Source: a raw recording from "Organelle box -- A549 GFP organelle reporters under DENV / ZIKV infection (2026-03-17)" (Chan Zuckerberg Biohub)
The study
Live A549 human lung adenocarcinoma cells, each well carrying one GFP-tagged organelle marker (NPM1, H2BC21, ACTB, SLC3A2 or G3BP1), were imaged in 3D every 6 hours on a spinning-disk confocal in two uninfected wells, one dengue-infected well and one Zika-infected well.

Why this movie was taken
It is one field of several from dengue well C1, part of a collection for comparing organelles across conditions; it was not chosen for what it shows. Left: GFP-tagged NPM1, a nucleolus marker, as a maximum projection that may not span the cells' whole depth, shown with gamma 0.7; the brightest parts can saturate. Right: label-free phase reconstructed from brightfield, one plane. There are 5 frames, at 0, 6, 12, 18 and 24 h after the first; filming began a few hours after virus was added, dose not given. Scale 0.353 µm per pixel. No channel reports which cells are infected. Cells can move, divide or detach unseen between frames. Bleaching, drift and focus are uncorrected. Fields of one well may overlap and are not independent replicates.

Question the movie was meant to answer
Do the NPM1 signal and the cells' appearance change over 24 h in the dengue-infected well, and does any change differ from uninfected or Zika-infected wells?

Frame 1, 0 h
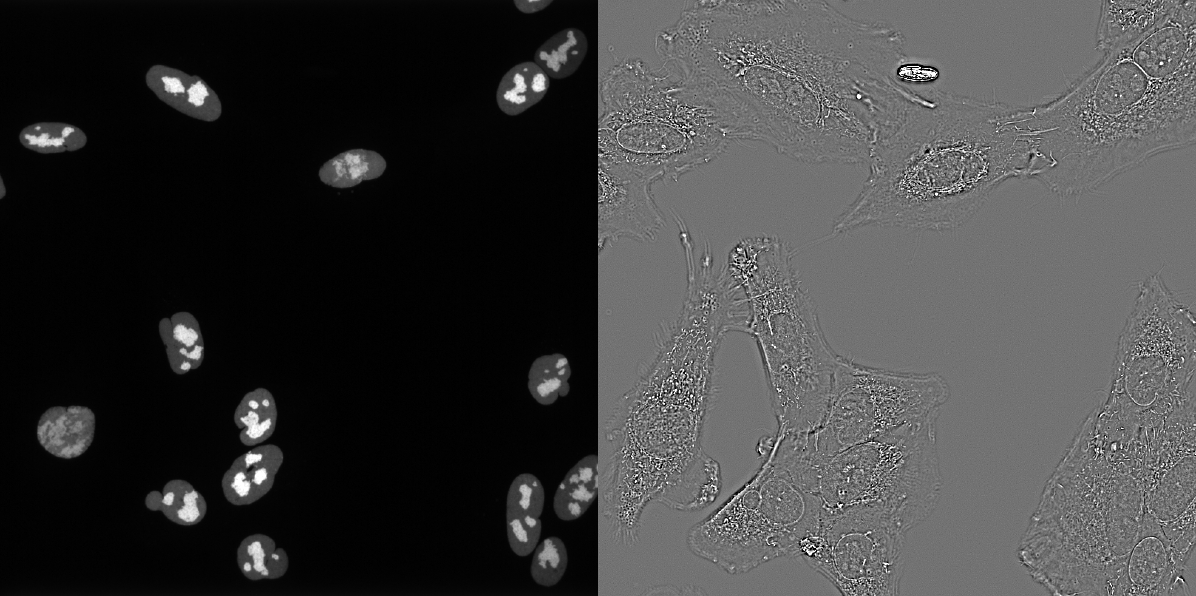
These A549 cells are mostly in interphase, with nucleoli that look built for active ribosome production. NPM1 is an abundant phosphoprotein that forms pentamers and, with RNA and other proteins, condenses into the outer granular component of the nucleolus, where ribosomal subunits are assembled. It also exchanges with a dilute nucleoplasmic pool, so its partitioning shifts when rRNA synthesis fails or when the nucleolus disassembles in mitosis. Dengue replicates its RNA on ER membranes in the cytoplasm, but in other work its capsid protein enters nuclei and nucleoli; the movie asks whether infection disturbs this compartment.

Here most nuclei hold one to several bright, irregular NPM1 bodies over a dimmer nucleoplasm, and the cytoplasm is essentially dark. One large, round nucleus differs: its NPM1 forms a dim, patchy network with little contrast against the nucleoplasm. That could be early prophase, nucleolar stress or natural variation, and a single frame cannot separate these. Several nuclei carry lobes or small buds, probably the irregularity usual in this cancer line.

In phase, the cells are spread and attached in loose groups, with granular cytoplasm around the nuclei and thin processes at some edges, so there is no widespread rounding. Virus has been present for a few hours, so this is not a true uninfected baseline, and no cell can be called infected.

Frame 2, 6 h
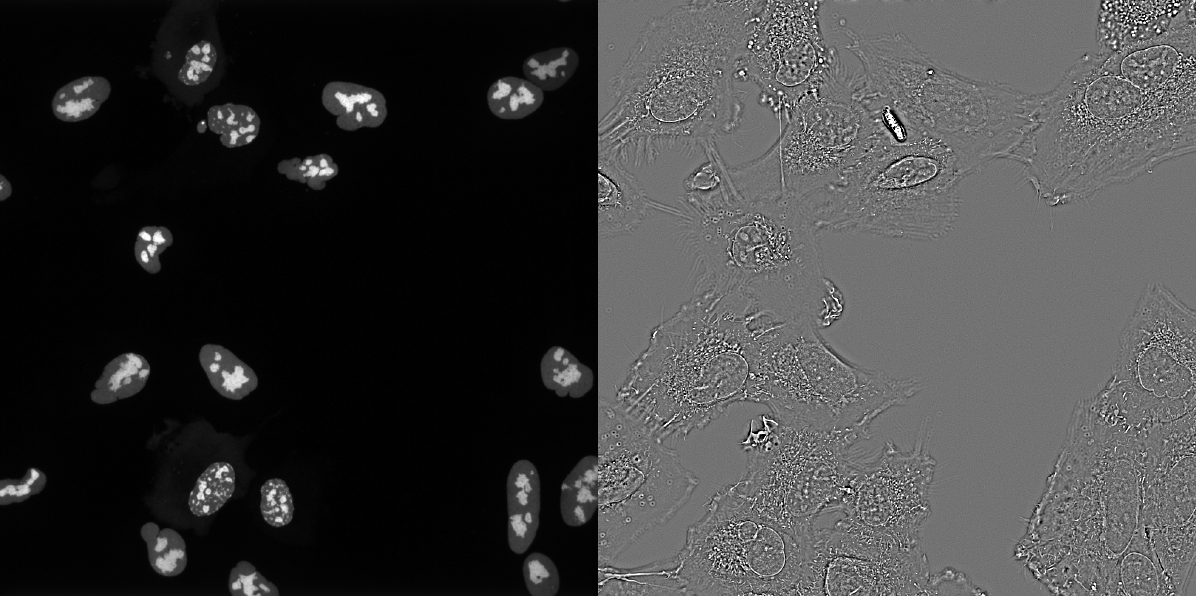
Four cells are probably rebuilding their nucleoli after division: a neighbouring pair in the lower left and another pair near the upper edge. In the lower pair NPM1 forms several larger bodies among many small foci; the upper pair looks similar with fewer fine foci, so it may be slightly further along. In other work, nucleolar proteins coat mitotic chromosomes or disperse, then collect in prenucleolar bodies at the chromosome periphery (PMC4032110), which give their material to growing nucleoli in early G1. All four cells also hold faint cytoplasmic NPM1, stronger in one member of each pair, which fits protein not yet re-imported. A small separate NPM1 body beside one upper nucleus is probably a micronucleus. Nucleolar stress or virus-linked redistribution could look similar, no mitosis was captured, and sisterhood is inferred. Matching cells occur in uninfected wells, so the state needs no virus.

The large nucleus with the dim network is no longer where it was. It may have divided or regained contrast, but neither pair can be traced to it, and daughters of a cell in prophase at 0 h should usually be past this stage.

Most other nuclei keep compact, bright nucleoli. The cells on the left have rearranged while those on the right largely held position, and phase shows most still spread, so there is no field-wide nucleolar collapse or cytopathic effect.

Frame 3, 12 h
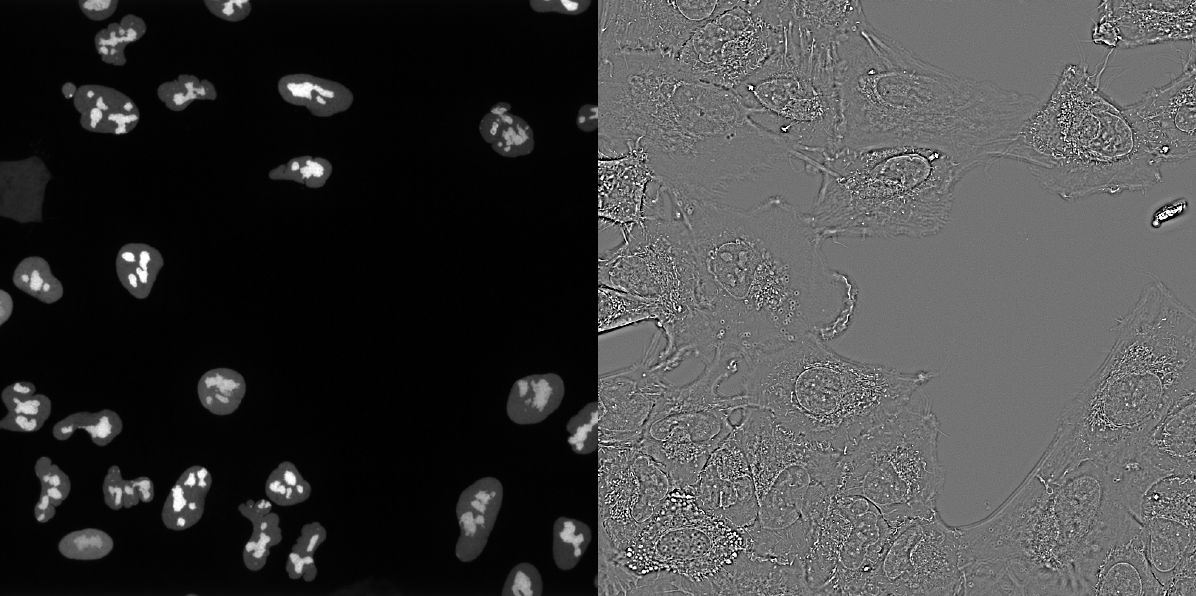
A cell at the left edge is probably in mitosis. NPM1 fills its visible body evenly, with no nucleus or nucleolus in the part in view, and phase shows a dense, angular body drawn in from its neighbours. Uninfected wells contain such a cell with a visible metaphase plate, so this is the expected release of NPM1 when nucleolus and nuclear envelope come apart; the cut-off part could still hide a nucleus.

The two speckled nuclei at lower left have probably finished rebuilding their nucleoli. Nuclei close to their former positions now hold a few compact NPM1 bodies without the fine foci, and the cytoplasm is dark there and around the upper group. This supports the early-G1 reading over lasting nucleolar stress, although six-hour gaps leave identities uncertain.

Visible nuclei have risen from about 20 to about 29 through division, migration or both, and the lower-left group is more crowded. About a third of the separate nuclei are now deeply lobed, in the lower-left and upper-left groups. The lobes may reflect uneven nuclear reassembly after mitosis or squeezing by neighbours, and their nucleoli remain bright.

One low-contrast nucleus near the lower left has raised nucleoplasmic NPM1 around a dim nucleolus, within a cell packed with refractile granules. Stress or early death fits, but uninfected wells hold similar cells, so infection need not be involved. Most cells remain spread with well-partitioned NPM1.

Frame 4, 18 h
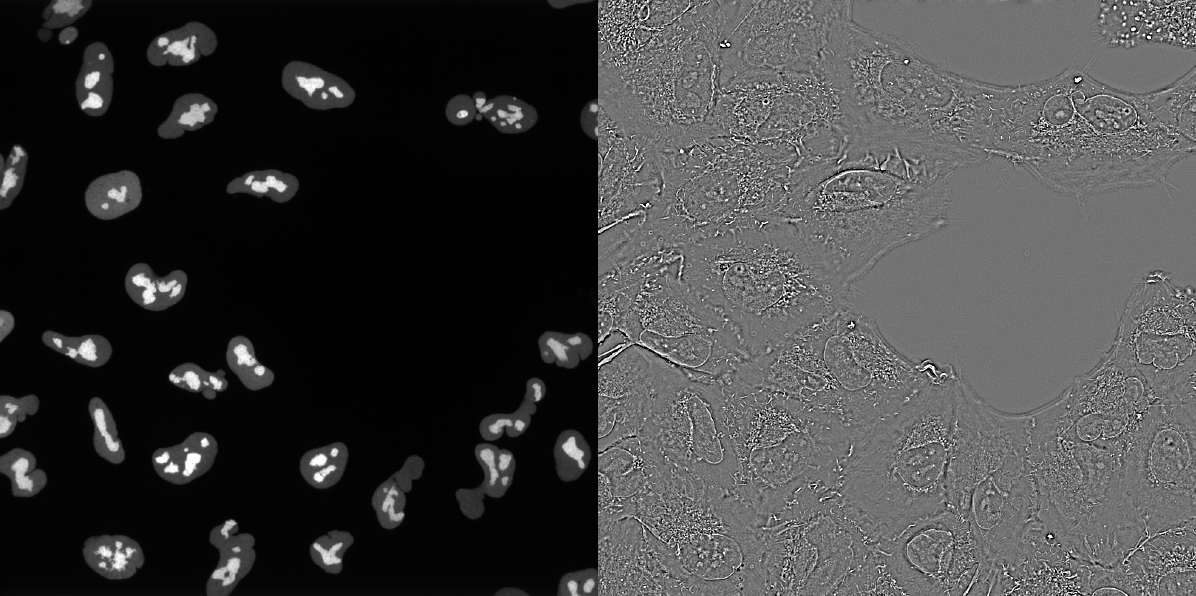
One division may have occurred in the centre-left. The round nucleus whose patchy NPM1 network stood out only weakly at 12 h (about 226 µm²) is no longer there, and two neighbouring, smaller nuclei (about 196 and 169 µm²) with compact, bright nucleoli lie close by. That fits a late-G2 or early-prophase cell dividing and rebuilding its nucleoli within six hours, but migration could bring in the same pair.

Lobed nuclei remain common and now appear at the lower right, where large, smooth nuclei stood at 12 h. Division with uneven nuclear reassembly could have made them, as could arrival or reshaping. Several lobes there hold nucleoplasmic NPM1 but no nucleolus, and may lack active rDNA. In the upper-right cell, a main nucleus, a smaller round one and tiny fragments sit side by side, probably from chromosome missegregation or splitting of the budded nucleus seen earlier. Neither is specific to dengue.

The mitotic-looking left-edge cell cannot be identified. Nor can the lower-left granule-packed cell: a nucleus about 10 µm from its position has many compact NPM1 bodies and no refractile granules around it, so it either recovered or was replaced. One nucleus at upper left has raised nucleoplasmic NPM1 around small nucleoli. Elsewhere NPM1 stays well partitioned, and cells have spread into the cell-free gap, arguing against widespread cytopathic effect.

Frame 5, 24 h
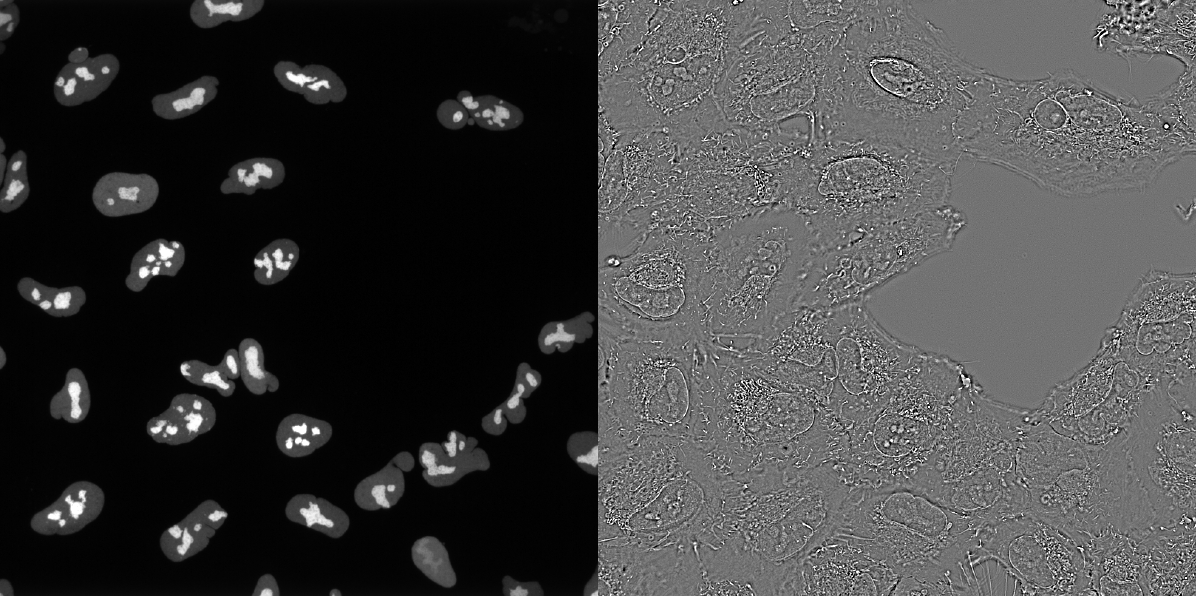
Most cells still keep NPM1 concentrated in large, irregular nucleoli and remain spread after 24 h of filming, so ribosome assembly sites have not visibly collapsed across this field. The upper-left nucleus with raised nucleoplasmic NPM1 persists without obvious progression, suggesting a tolerated state rather than rapid death. Another low-contrast nucleus, with a dim nucleolus, now sits near the lower edge, possibly newly arrived, stressed or approaching mitosis.

The clearest decline is at the upper-right edge, where the visible part of a granule-packed cell is now smaller and rough, and NPM1 within it is reduced to faint rounded blobs instead of a nucleus with nucleoli. It is probably dying with its nucleus breaking up, although much of it lies outside the field. A shrunken, blebbed cell also occurs in an uninfected well, so infection cannot be assigned as the cause.

The upper-right cell keeps its main and smaller nuclei, so this split architecture is compatible with short-term survival. Elsewhere lobes change shape and the lower-left crowding eases, probably through migration. Whether any of this is dengue-specific requires the uninfected and Zika wells.

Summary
NPM1 condenses with RNA and proteins into the nucleolar granular component, where ribosomal subunits assemble, and exchanges with a dilute nucleoplasmic pool. At every time point, most A549 nuclei here kept bright, irregular nucleoli over a dimmer nucleoplasm. At 0 h, one large round nucleus instead held a dim, patchy network. At 6 h, two pairs of neighbouring cells carried small NPM1 foci and faint cytoplasmic NPM1, consistent with early G1. By 12 h, nuclei near the lower pair's positions had compact nucleoli in dark cytoplasm, consistent with completed rebuilding. Also at 12 h, a left-edge cell with evenly dispersed NPM1 was probably in mitosis, and a granule-packed cell held a low-contrast nucleus; neither could be followed. Lobed nuclei were common from 12 h. Visible nuclei roughly doubled over the movie through division, migration or both, and cells spread into part of the cell-free gap. By 24 h, one granule-packed cell at the upper-right edge was probably dying.

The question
This movie answers the question partly. NPM1 stays concentrated in nucleoli in most cells, with a median nucleolus-to-nucleoplasm ratio of about 6 throughout and no field-wide dispersal, rounding or detachment. Local changes include low-contrast nuclei at 12 and 24 h, raised nucleoplasmic NPM1 in one upper-left nucleus at 18 and 24 h, and one failing cell at 24 h. Companion fields give a limited comparison. Early-G1-like pairs, a mitotic cell with dispersed NPM1, granule-packed cells and a dying cell all occur in uninfected fields. Low-contrast nuclei were fewer here (about 9% of measured nuclei over all times) than in three uninfected fields (38–39%) or another dengue field (35%), so they do not mark dengue. Lobed nuclei rose to about a third at 12 h, above the uninfected fields then, but by 24 h were about a fifth, against 11–22% in uninfected fields and 63% in one crowded Zika field. These are few fields, touching nuclei were left out, and no control shows whether the Zika excess reflects virus or crowding. No dengue-specific change is evident, but infected cells are unmarked and a subtle or minority effect could be missed.

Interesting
1. Some nuclear lobes contain nucleoplasmic NPM1 but no nucleolus, clearest at lower right at 18 h. They may lack active rDNA. The pattern is fairly clear, the cause uncertain. DNA staining, rDNA FISH and lamin imaging, with lobe counts at matched crowding in all wells, would test this.

2. The upper-right cell has a main nucleus, a smaller round one and fragments at 18 and 24 h, after a budded nucleus nearby at 12 h. NPM1 bodies in the smaller nucleus suggest it can support a nucleolus. The persistence is fairly secure, the origin is not. Imaging every few minutes with H2B and lamin markers would separate missegregation from bud separation; nascent-RNA labelling would test nucleolar activity.

3. The upper-left nucleus keeps raised nucleoplasmic NPM1 around small nucleoli from 18 to 24 h. Low rRNA synthesis, higher reporter expression or infection could explain this; low-contrast nuclei in uninfected wells show infection is not required. Nascent-RNA labelling, total NPM1 measurement and dengue antigen staining of the same cell would distinguish them.

